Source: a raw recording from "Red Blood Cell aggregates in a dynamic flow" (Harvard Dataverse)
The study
The authors developed an automatic method to detect red blood cell aggregates in microchannel flow. Human cells in their own plasma are entrained and sheared by a second fluid stream. The collection covers two samples, three hematocrits and five flow rates, one recording each; sample and temperature are confounded.

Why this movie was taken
It is one condition of that series: sample #6, 10% hematocrit, 23 °C, 20 µL/hr, listed shear rate 13.4/s. Transmitted light, 20X, about 0.54 µm/pixel (inferred). One panel, cropped to the blood layer, with entraining fluid above, wall below and flow right to left (all inferred). Only the processed video exists. Tints are not stains or identities: they code detected size in each frame, blue small, green medium, red large (order inferred, limits unknown). Small black circles appear to mark centroids. Touching or overlapping cells may be tinted as one object, so a colour change need not mean binding or break-up. 60 frames, 0.125 s apart, 0 to 7.4 s, subsampled from 160 frames/s; cells move more than their own diameter between frames, so individuals may not be trackable. Motionless specks are probably dirt. No stimulus is recorded; time since flow onset is unknown.

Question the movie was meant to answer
What sizes of cells and groups does the method detect in this flow condition, where in the layer do they lie, and does the mix vary over the recording?

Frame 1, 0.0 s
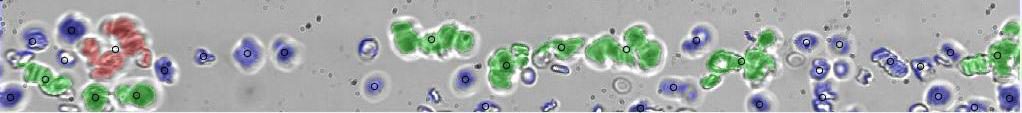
Human red cells are flowing in their own plasma, carried and sheared by a second fluid stream. Each is a flexible, biconcave disc without a nucleus. In plasma, fibrinogen and other large proteins are known to draw discs together face to face into rouleaux, by bridging or depletion, against the repulsion of their negatively charged surfaces. This attraction is weak and reversible: gentle shear brings cells into contact, while stronger shear pulls stacks apart. The recording asks what balance of single cells and groups exists at a listed 13.4/s, and whether it holds.

The blood is already partly aggregated. Many objects in the small class are dispersed cells, seen face-on or tilted, alongside several medium groups and one large cluster toward the downstream end. Cross-banding in the medium group beside that cluster fits discs stacked as a rouleau, whereas the lumpy outlines of larger groups suggest stacks joined at angles, or cells merely overlapping. Some small-class objects are banded too, so that class probably includes short stacks. The biggest groups lie in the middle and upper layer, and small objects extend down to the wall. Cell-poor plasma gaps separate them, so local crowding is uneven. One frame cannot show whether groups are forming or breaking.

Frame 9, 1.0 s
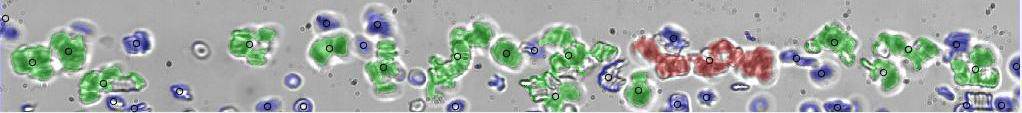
The layer carries a fresh stretch of partly aggregated blood past the camera, but not all of it at one speed. Sharply focused mid-layer cells travel downstream at roughly 0.6–0.7 mm/s, so most of their first population has left. Haloed cells along the upper edge make about 0.38 mm/s and haloed cells near the wall only about 0.2 mm/s, so some of those remain. Medium groups are more prominent now, but each frame samples different blood, so this need not mean net aggregation.

Large clusters recur, one to three per frame. A likely single cluster changes over 0.4–0.6 s from a knot to an arched stack, then a slanting chain, as expected if shear turns and bends flexible, weakly held stacks. The large object now present probably includes a neighbour that was separate 0.1 s earlier; catching up in faster fluid could explain this, but overlap would look the same.

Aggregates are not confined to the middle and upper layer, as I suggested: the 0.5 s cluster reached almost to the wall, where short banded stacks fitting rouleaux now lie, one only partly detected.

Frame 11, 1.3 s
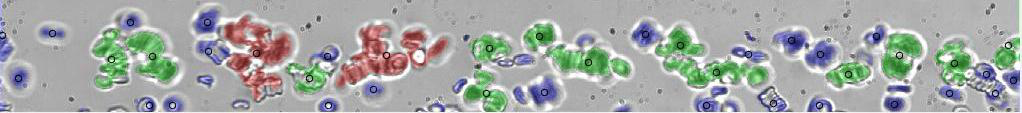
Shear is tumbling a rouleau near the wall without breaking it. The banded stack I noted at 1.0 s advances about 56 µm per 0.125 s (roughly 0.45 mm/s): it is level at 1.0 s, has its upstream end raised at 1.1 s, and has tipped past upright by 1.3 s, while its discs stay together. It lags the sharply focused mid-layer cells (about 0.6 mm/s), a gradient that would turn stacks this way and let upper cells overtake lower ones. Yet it outruns haloed cells near the wall, at about 0.2 mm/s, so depth as well as height probably sets speed.

Two large clusters are now present. The downstream one probably comes from an upper and a lower medium group lying close together at 1.0 s, counted as one by 1.1 s and still one now. The other may be the 1.0 s cluster, counted as separate medium groups at 1.1 s and as one again now. Such reversals suggest contact or overlap across narrow gaps, not net growth. Near the inflow edge, a barely tinted banded clump is scored as small fragments, so the method can also undercount aggregates.

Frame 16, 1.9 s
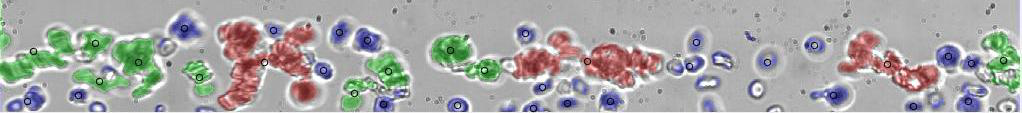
Red cell groups keep meeting and separating as they are carried along, so the detected size mix fluctuates without a clear trend. Three large clusters are counted now, against two at 1.3 s, but the intervening count ran from two to four.

Two groups, matched on the assumption that they travel at the fast mid-layer speed of about 0.6 mm/s, may show why. The large downstream cluster passed as a large object, then adjacent medium ones, then large again. The elongated middle cluster probably combines a medium group with one that itself was scored large at 1.6 s. Flips within 0.125 s fit narrow gaps or overlap better than repeated bonding and rupture, although weak contacts could also form.

The near-wall rouleau stays intact at about 0.45 mm/s and keeps tumbling end over end: level again at 1.4 s, tilted at 1.5 s and tipped past upright at 1.6 s. A half-turn in roughly 0.375 s is close to the 0.47 s that 13.4/s would give a compact particle. By 1.8 s it has caught up with a slower haloed group, at about 0.2 mm/s, and is lost against it. The fragmentary clump from the inflow edge resolved at 1.4 s into a banded rouleau, supporting the undercount. Behind the middle cluster lies a stretch of mostly dispersed cells, so aggregates arrive unevenly.

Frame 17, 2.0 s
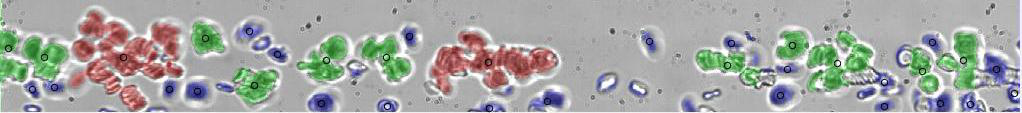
Shear is shifting members within the middle large cluster while keeping it together, and the large count falls from three to two, still within the earlier fluctuation. At about 0.4 mm/s, near the speed of haloed cells above it, the elongated middle cluster probably maps onto today's middle large one: its area is nearly unchanged, about 1,100 µm², and its upper lobe is still in place. A faster pairing, with its front split off as a medium group, fits the shapes less well. The upstream cluster probably became medium groups, one trailing a barely tinted banded stack, so that loss is partly detection rather than break-up.

The downstream cluster remains large and somewhat broader, but the match is too weak to say which members it kept.

Two banded stacks arriving upstream fit rouleaux but are largely untinted or scored in pieces, again undercounting aggregation. The sparse stretch has travelled downstream with the groups, so it reflects uneven supply, not local dispersal.

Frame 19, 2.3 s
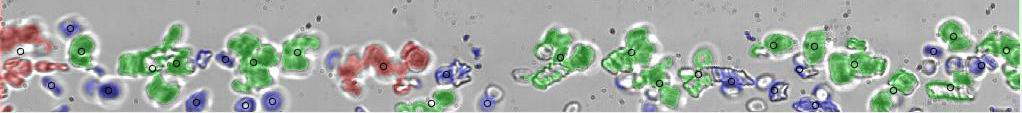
Shear is rearranging loose clusters while stacked discs stay together, so detected sizes shift again without a trend: large clusters go from two to three and back to two. At about 0.6 mm/s, one upstream medium group and its attached banded stack probably became the broad large cluster at 2.1 s, then the two medium groups now just upstream of the cell-poor gap. Brief contact or overlap explains this most simply, though a weak junction could have parted.

The elongated middle cluster probably contributed to a compact large one, now scored medium at nearly the same extent. That fits a group near the size limit better than real shedding. I cannot trace the front of the present large cluster.

A banded stack that entered at 2.0 s probably persists, carried at roughly 0.55 mm/s with its discs still face to face. It is now partly scored as small, so the small class again hides a rouleau. The crowded upstream half holds no large objects, only medium groups and small ones, so crowding alone does not set the detected size.

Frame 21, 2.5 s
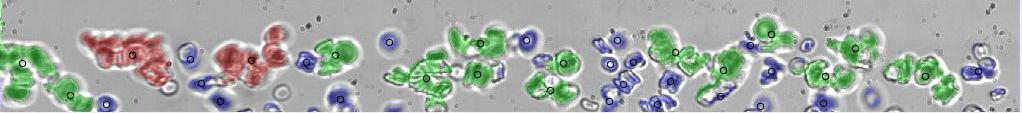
Shear is turning another rouleau near the wall without pulling its discs apart. A banded stack that was nearly level at 2.3 s probably persists through 2.4 s to now, moving at about 0.5 mm/s, between the earlier near-wall and mid-layer estimates. Its upstream end has risen, the sense of rotation expected if plasma flows faster above than below. Its score changes from medium to small and then becomes partial beside a medium group, so the detected size changes while the aggregate does not.

At the downstream edge, a bent banded stack lies against a second one at an angle, which fits branched rouleaux. The field boundary cuts this group, so its medium score may be too low.

Large clusters stay at two, but faster groups cannot be paired reliably enough to say whether these joined or broke. They remain downstream, while medium groups and dispersed small objects, some banded, fill the upstream half: uneven supply, with no clear trend in aggregation.

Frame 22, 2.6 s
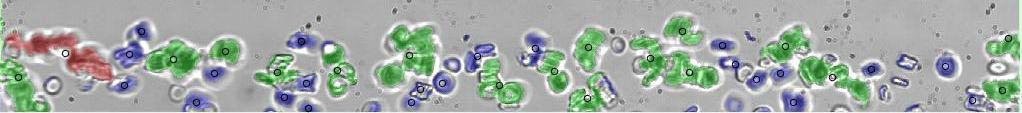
Shear is drawing out one large cluster while another is probably scored down to medium, so large objects fall from two to one without needing break-up. The slanting chain now near the outlet is probably the front cluster: it keeps that outline and would have moved at about 0.29 mm/s, near the roughly 0.35 mm/s of haloed cells along the upper edge. For it to be the rear cluster, cells would have had to travel at about 0.8 mm/s. The rear cluster more probably became the medium group, and perhaps its round neighbour, just behind the chain, at 0.2–0.3 mm/s. Both matches are weak, because outlines change between frames.

Cross-banding persists in upright and tilted medium groups, consistent with rouleaux carried at several angles. Farther upstream, a cell-poor stretch holds small objects and two short, untinted banded pieces, probably stacks missed by the method, before another crowded group enters. Where a bent banded object lay at 2.5 s, two separate small ones now sit; at these speeds they are probably different cells, not its fragments.

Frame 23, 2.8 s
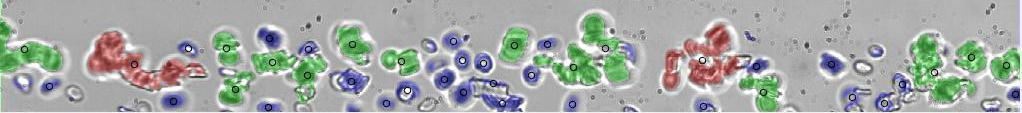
The flow has brought a new downstream population, and two large clusters are now counted instead of one, still within the earlier range. The old slanting chain has at least mostly left: at its earlier 0.3 mm/s, only its rear would remain at the outlet, where a curved medium group now lies, although at 0.6 mm/s that group would be a follower.

The downstream large object, a compact knob trailing a chain, has no single clear precursor. It probably combines medium and small objects that followed the old chain. A narrow neck joins its last, edge-on piece, which suggests a weak contact or simple overlap rather than one firmly bound rouleau.

The other large cluster, with blocky members at several angles, may be two adjacent medium groups now counted together. That pairing needs roughly 0.5 mm/s and is uncertain. This cluster lies in the upstream half, so the recent absence of large objects there was temporary. Between the clusters, dispersed cells sit beside medium groups, with banded pieces near the wall. Uneven arrival and regrouping still explain the mix without net aggregation.

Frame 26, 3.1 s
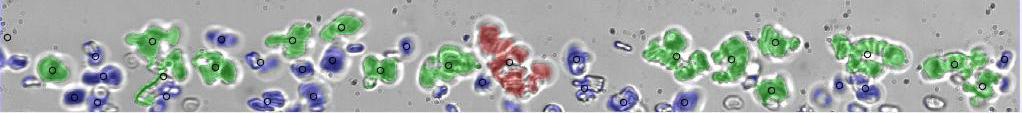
Shear is turning a rouleau near the wall without pulling its discs apart. A banded stack, probably the same one throughout, covers about 58 µm per 0.125 s (near 0.46 mm/s). Its upstream end lies low at 2.8 s, is level at 2.9 s, then rises until the stack stands steeply. This supports the earlier sense of rotation, driven by faster plasma above. It stays in the small class until it now meets a medium group above it and is scored medium, a change that fits contact or overlap rather than growth.

Large clusters end at one, after one at 2.9 s and two or three at 3.0 s, where an edge fragment is ambiguous. An arched, banded aggregate entering at 3.0 s probably keeps its form but drops to medium, perhaps because cells beneath it are now counted separately. The present large cluster probably joins two medium groups that lay on the same slant at 3.0 s: its upper, haloed lobe can be followed from 2.9 s at about 0.33 mm/s. Behind it, a fan-like banded stack near the wall is mostly untinted, so aggregation is again undercounted, with no net trend.

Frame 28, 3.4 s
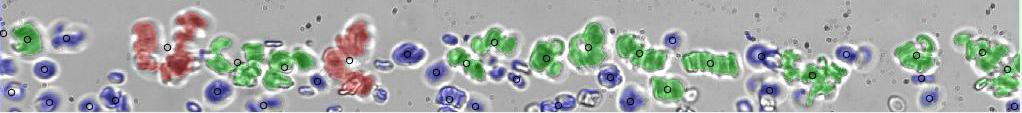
Faster cells are passing beneath slow haloed groups, joining and leaving their counts, so large objects rise from one to two without showing net aggregation. The upper, haloed lobe of the 3.1 s cluster can probably be followed through 3.3 s to now at about 0.3 mm/s. Its partner below trails it at 3.1 s, most of the mass below lies ahead of it at 3.3 s, and different pieces lie beneath it now. The slant therefore flips from downstream-high to upstream-high, but probably by exchange of members: a rigid turn of about 90° in 0.125 s would exceed the roughly 50° that 13.4/s would give a compact particle. The other large object, folded around a plasma pocket, is mainly two haloed groups already side by side at 3.3 s. They advance at about 0.33 mm/s and are now bridged from below, by contact or by overlap at another depth.

A probable single edge-on cell, untinted and at nearly constant height in the upper-middle layer, advances about 93 µm per 0.125 s (near 0.74 mm/s), so my 0.6 mm/s does not cover the whole middle layer. Upstream, a level stack with clear cross-banding fits a rouleau and is scored medium, while short banded pieces near the wall remain small or untinted.

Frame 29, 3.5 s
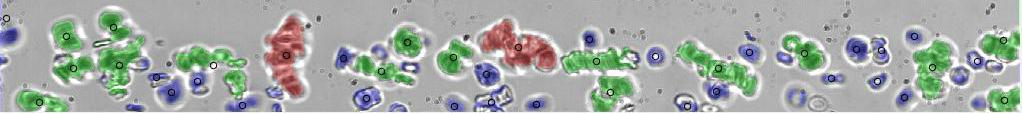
Faster cells are moving out from beneath one loose cluster, while shear turns another and brings two groups together, so two large objects remain without being the same two. The two haloed arms of the cluster folded around a plasma pocket can be followed at about 0.34 mm/s, still side by side and little changed. The mass that bridged them is now scored as separate medium groups, four objects in all, so the join was a weak contact or mere overlap. Sharper groups farther upstream make about 0.5 mm/s, so depth probably separates slow from fast better than place along the layer.

The other large cluster keeps its span but swings from upstream-high to upright, as faster plasma above would turn it, its upper lobe advancing at about 0.28 mm/s. Upstream, two neighbouring medium groups close their gap and are counted as one large object, while the level rouleau behind them probably stays intact and medium. This again fits regrouping, not net aggregation.

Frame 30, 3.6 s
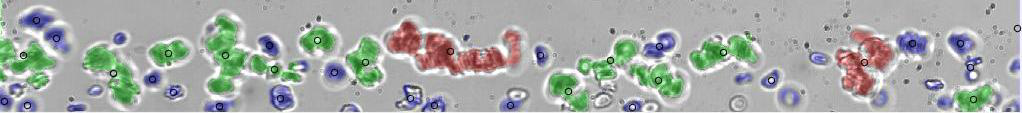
Shear is probably bringing the upstream large cluster into line with the rouleau behind it, so a composite group now counts as one large object. The sequence of groups suggests roughly 0.4 mm/s here. At that speed, the cluster's lumpy front can still be recognised, followed by a banded tail that was the level medium rouleau at 3.5 s. The tail keeps its cross-bands while its upstream end bends upward, the turn expected from faster plasma above. End-on adhesion is possible, but a closed gap or overlap would look the same.

The upright large cluster probably becomes the tall medium group downstream, at nearly the same height but with a looser outline. Its match implies only about 0.25 mm/s, slower than its neighbours, so loosening, partial detection and mistaken pairing all remain possible. Upstream, another large cluster probably comes from a medium group, though less certainly. Large objects therefore stay at two through exchange between classes, without evidence of net aggregation.

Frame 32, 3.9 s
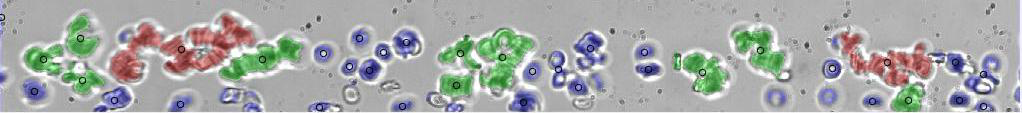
Shear is probably redistributing contacts along a train of groups, so one aggregate trades members while large objects stay at two. At roughly 0.4–0.5 mm/s, the composite of cluster plus rouleau shortens and thickens by 3.8 s, as if its tail folds against its front. By 3.9 s, its upper lobe seems to be counted with the two medium groups just ahead, while its tail is scored separately as a medium, upstream-high stack. The tail's rising upstream end again fits faster plasma above. Such an exchange suggests that the earlier end-on join was only weak contact or overlap, with a new one opposite it.

Upstream, two medium groups probably join as a sprawling large object at 3.8 s, then become several medium ones. The current upstream cluster may come from a medium group cut by the inflow edge. Between clusters, five or more dispersed cells now occupy one stretch, too many to come from the single doublet there before. Uneven supply and reversible regrouping still suffice.

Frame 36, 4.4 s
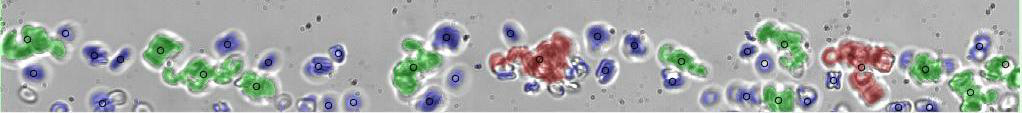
Shear is driving upper groups past slower stacks beneath them, briefly making large clusters. Upper members of the assembly just downstream of mid-field advance at about 0.35 mm/s, while the banded rouleau below makes about 0.2 mm/s. The upper members start behind it at 3.9 s, lie above it at 4.0 s and, with it, count as one large object at 4.1 s. By 4.4 s they lead, leaving a slanting chain of medium groups. The encounter apparently formed no bond strong enough to hold them together, although slight adhesion or mere overlap would look similar.

The same overtaking probably explains the upstream large cluster: a mid-layer chain now lies over a lower stack. The other large cluster probably persists from 4.3 s, perhaps adding a cell ahead. The large count runs 2, 1, 2, 1, 2: encounters, not net growth.

A haloed near-wall rouleau with a cell trailing it can be followed throughout at about 0.14 mm/s, its discs still stacked, whereas sharply focused cells low in the layer still make about 0.4 mm/s; depth probably separates them. The flow is also slowing: haloed cells along the upper edge fall from about 0.35 mm/s at 3.6 s to about 0.28 mm/s now.

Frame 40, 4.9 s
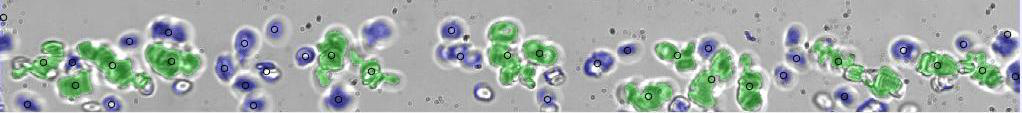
Shear is carrying fast upper groups past slow stacks near the wall, and contacts change hands as they pass. An upright banded stack, probably one rouleau throughout, moves at about 0.17 mm/s. It counts with an upper cluster as one large object at 4.4 s and stands alone at 4.5 s. At 4.6 s it meets an arch that had just been counted with the stack behind it. Downstream, a lower medium group holds a steady height at 0.19 mm/s, is counted as large when an upper group reaches it at 4.8 s, then is separate by 4.9 s as upper cells lead.

Mid-layer groups, about twice as high above the presumed wall, make roughly 0.38 mm/s. Haloed cells along the upper edge, higher still, make only about 0.24 mm/s, down from 0.38 mm/s in the first two seconds. Speed therefore does not rise steadily with height, probably because groups lie at different depths, and a gradient taken between two of them cannot test the listed shear rate. The flow has also slowed, so the early mid-layer speed of about 0.6 mm/s no longer applies.

The large count runs 2, 2, 1, 2, 0. Medium groups remain plentiful at zero, so this reflects lost contact or overlap, not dispersal into single cells.

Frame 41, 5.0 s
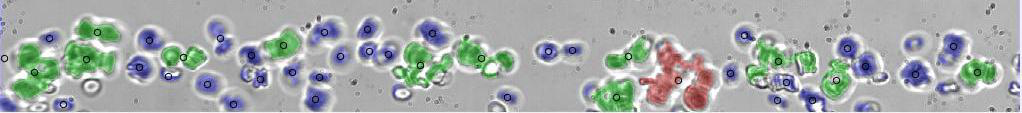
Shear probably brings two neighbouring medium groups into contact or overlap, so the large count returns from zero to one without new aggregate entering. The arched large cluster keeps nearly the combined span and two-column arrangement of the pair seen at 4.9 s, and moves at about 0.21 mm/s. A thin bridge now joins the columns. It may be a weak attachment or simple overlap, and a small cell above may have been counted in.

Neighbours again move at very different speeds. A lower medium group just ahead makes only about 0.13 mm/s, while mid-layer groups near the outlet, with a small cell above them, make roughly 0.35 mm/s. Haloed cells along the upper edge make about 0.23 mm/s, between the two, so height alone does not order the speeds and depth probably contributes.

Farther downstream, a stretch holds mostly small objects, some banded, where one medium group probably should have arrived. It may have loosened or been scored in pieces, so losses and gains remain mixed.

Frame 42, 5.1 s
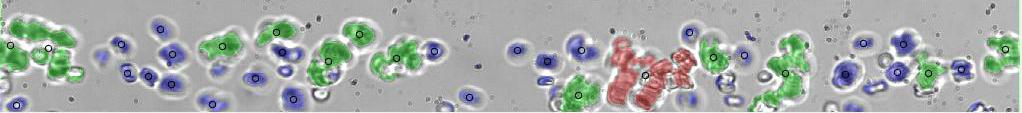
Shear keeps one large cluster assembled while a neighbour apparently catches it up, so the large count holds at one. The cluster keeps its two columns, travels at roughly 0.15 mm/s and gains a banded member on its upstream side, probably the small object that trailed it at 5.0 s. The thin bridge between columns has filled in as discs there become more clearly stacked. Closer contact is possible, but rotation into a more edge-on view would look similar.

The upper medium group just ahead has probably become small objects, one only partly tinted, so missed area and loosening are hard to separate. Upstream, a medium group seems to link with small cells above and below it, making a tall chain still scored medium.

A near-wall cell advances at about 0.16 mm/s and a mid-layer group at about 0.36 mm/s, so upper cells can still overtake lower ones. Haloed cells along the upper edge hold about 0.24 mm/s, so these two do not define one gradient through the layer. Regrouping continues without net aggregation.

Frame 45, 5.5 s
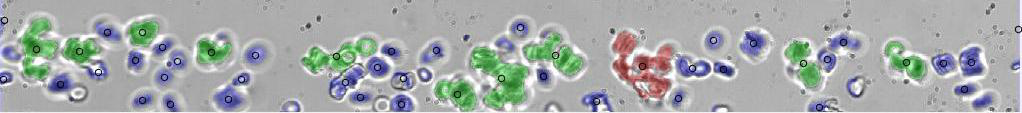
Shear is opening one large cluster and assembling another, so the large count runs 1, 1, 0, 1. Today's large cluster lies almost where the old one was, but is probably different. The old one was carried at roughly 0.2 mm/s, gave up its forward members by 5.4 s and is now probably the medium column downstream. Its top has moved ahead of its base, as faster plasma above would make it. The new cluster probably combines a medium group, part of the tall chain seen at 5.1 s, with small cells just above and ahead. Two more medium groups have closed up and are scored as one. Contact or overlap still explains both changes.

A near-wall cell, followed throughout, makes only 0.09 mm/s, while upper and mid-layer matches make 0.22–0.3 mm/s. The flow is now clearly slower than at the start: haloed cells make about 0.23 mm/s along the upper edge and about 0.1 mm/s near the wall, roughly half to two-thirds of their early speeds. What slowed it is not recorded.

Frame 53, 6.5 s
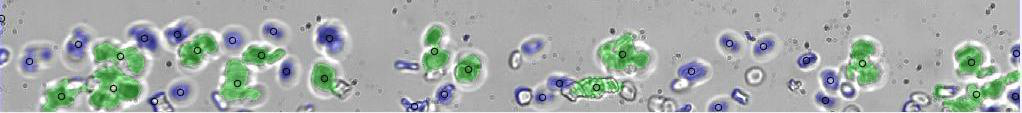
Depth as well as height is setting how fast these cells travel. A sharply focused, banded rouleau enters at 6.0 s low in the layer with a ring-like cell behind it, and both hold about 0.37 mm/s. The haloed group above makes only 0.24 mm/s, so the lower rouleau passes beneath it by 6.5 s without being counted with it. Another haloed cell or short stack near the wall makes 0.09 mm/s. The rouleau probably lies at a different, faster depth. It also turns from steep, downstream end high, to nearly level with its discs together, and its score rises from small to medium.

Among haloed groups, an upper one at about 0.3 mm/s reaches a lower pair at 0.19 mm/s; they count as large at 5.8 and 5.9 s and separate by 6.0 s. The pair joins others from 6.1 to 6.4 s, then splits. No large cluster remains, though medium groups persist: transient contact or overlap in projection, not net disaggregation.

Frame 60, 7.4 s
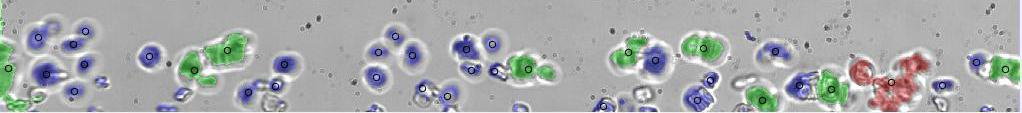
Fast rouleaux at a different, probably better-focused depth are passing slower haloed groups, making large objects appear without lasting attachment. The sharply banded rouleau from 6.5 s keeps about 0.4 mm/s, leaving behind the haloed group it passed (0.24 mm/s). It tumbles end over end with its discs together: its upstream end rises until the stack is upright at 6.9 s, then tips over by 7.0 s, turning slowly while level and fast while upright, as shear turns an elongated body. By 7.1 s it coincides with a slower mid-layer group and they count as large; at 7.3 s a slow column just ahead probably joins the count. It has now left, and both partners are scored separately, the first as small.

Upstream, another sharp rouleau at about 0.29 mm/s counts as medium with one 0.12 mm/s group, then with the next, and now probably lies alone in the small class. Passing two partners without slowing favours overlap at different depths over bonding.

Today's large cluster is mainly a medium group plus a small object just ahead. The large count has not exceeded one since 4.9 s, below the earlier one to four, so my repeated "no trend" was too firm. The detected cell area is also nearly 30% below its level at 1–4 s, so thinner supply could explain the decline.

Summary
Human red cells travel in plasma, whose large proteins are known to stack them weakly and reversibly into rouleaux. Shear from the faster stream turns these stacks and slides groups past one another. The blood is already partly aggregated at 0.0 s, with dispersed cells, banded stacks and lumpy clusters. Clusters repeatedly gain and lose members, while trackable rouleaux tumble end over end with their discs together (1.0–1.6 and 6.0–7.0 s). From 3.3 to 3.5 s, two haloed groups are counted as one large object when another mass bridges them, then separate; from 3.9 to 4.9 s, upper groups reach slower lower stacks, count with them, then lead.

Sharply focused cells outrun haloed ones in the middle and lower layer. The flow also slows, mostly between 3.6 and 4.8 s: haloed cells along the upper edge fall from 0.38 to 0.23 mm/s, those near the wall from about 0.2 to 0.1 mm/s, and sharp mid-layer cells from roughly 0.67 to 0.47 mm/s. The cause is not recorded. Blood is replaced throughout, so the movie shows reversible grouping in uneven supply, not the fate of one population.

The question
The movie answers this partly. All three detected classes occur; medium objects begin near 170 µm² and large ones near 580 µm². Small and medium objects are present in every frame shown. Large ones number one to four before 4.9 s (mean 1.9) and never more than one afterwards. Most large-class and medium-class area lies about 10–40 µm above the presumed wall, with little difference between the two; small objects extend closer to it, and the strip beneath the inferred fluid boundary is mostly empty of cells.

The mix fluctuates, with fewer large objects late, but medium groups persist. Uneven supply, projection overlap and missed or fragmented banded stacks prevent reading class counts as true aggregation. A study with a similar two-fluid system also reports aggregates overlapping from different planes of the channel (PMC6053157).

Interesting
1. Rouleaux outlast the clusters they join. Face-to-face stacks keep their banding through half-turns or more, whereas links between groups open within 0.125–0.5 s. Broad disc contacts may hold better than small side contacts. Confidence is moderate, because many links may be overlap. Test: track all frames at 160 per second with depth-resolved imaging, comparing plasma with non-aggregating buffer.

2. Sharp, banded rouleaux outrun haloed groups at similar heights, from 1.0 s (about 0.45 against 0.2 mm/s near the wall) to 7.4 s. They probably occupy a faster depth, so one size count mixes different shear histories. Confidence is moderate. Test: focus stepping or holography, with tracer beads to map velocity.

3. Large objects became rarer as the flow slowed, although slower shear is expected to favour aggregation; at 10% hematocrit, aggregates grew below 10/s (PMC6053157). Detected cell area fell by nearly 30% from 1–4 s to the end, so fewer cells arriving may explain the decline. Sibling recordings agree that shear alone does not set the count: large objects averaged about 5 per frame at 10 µL/hr, 1.5 here and 3 at 35 µL/hr. Confidence is low. Test: longer, repeated recordings measuring local hematocrit and flow together.

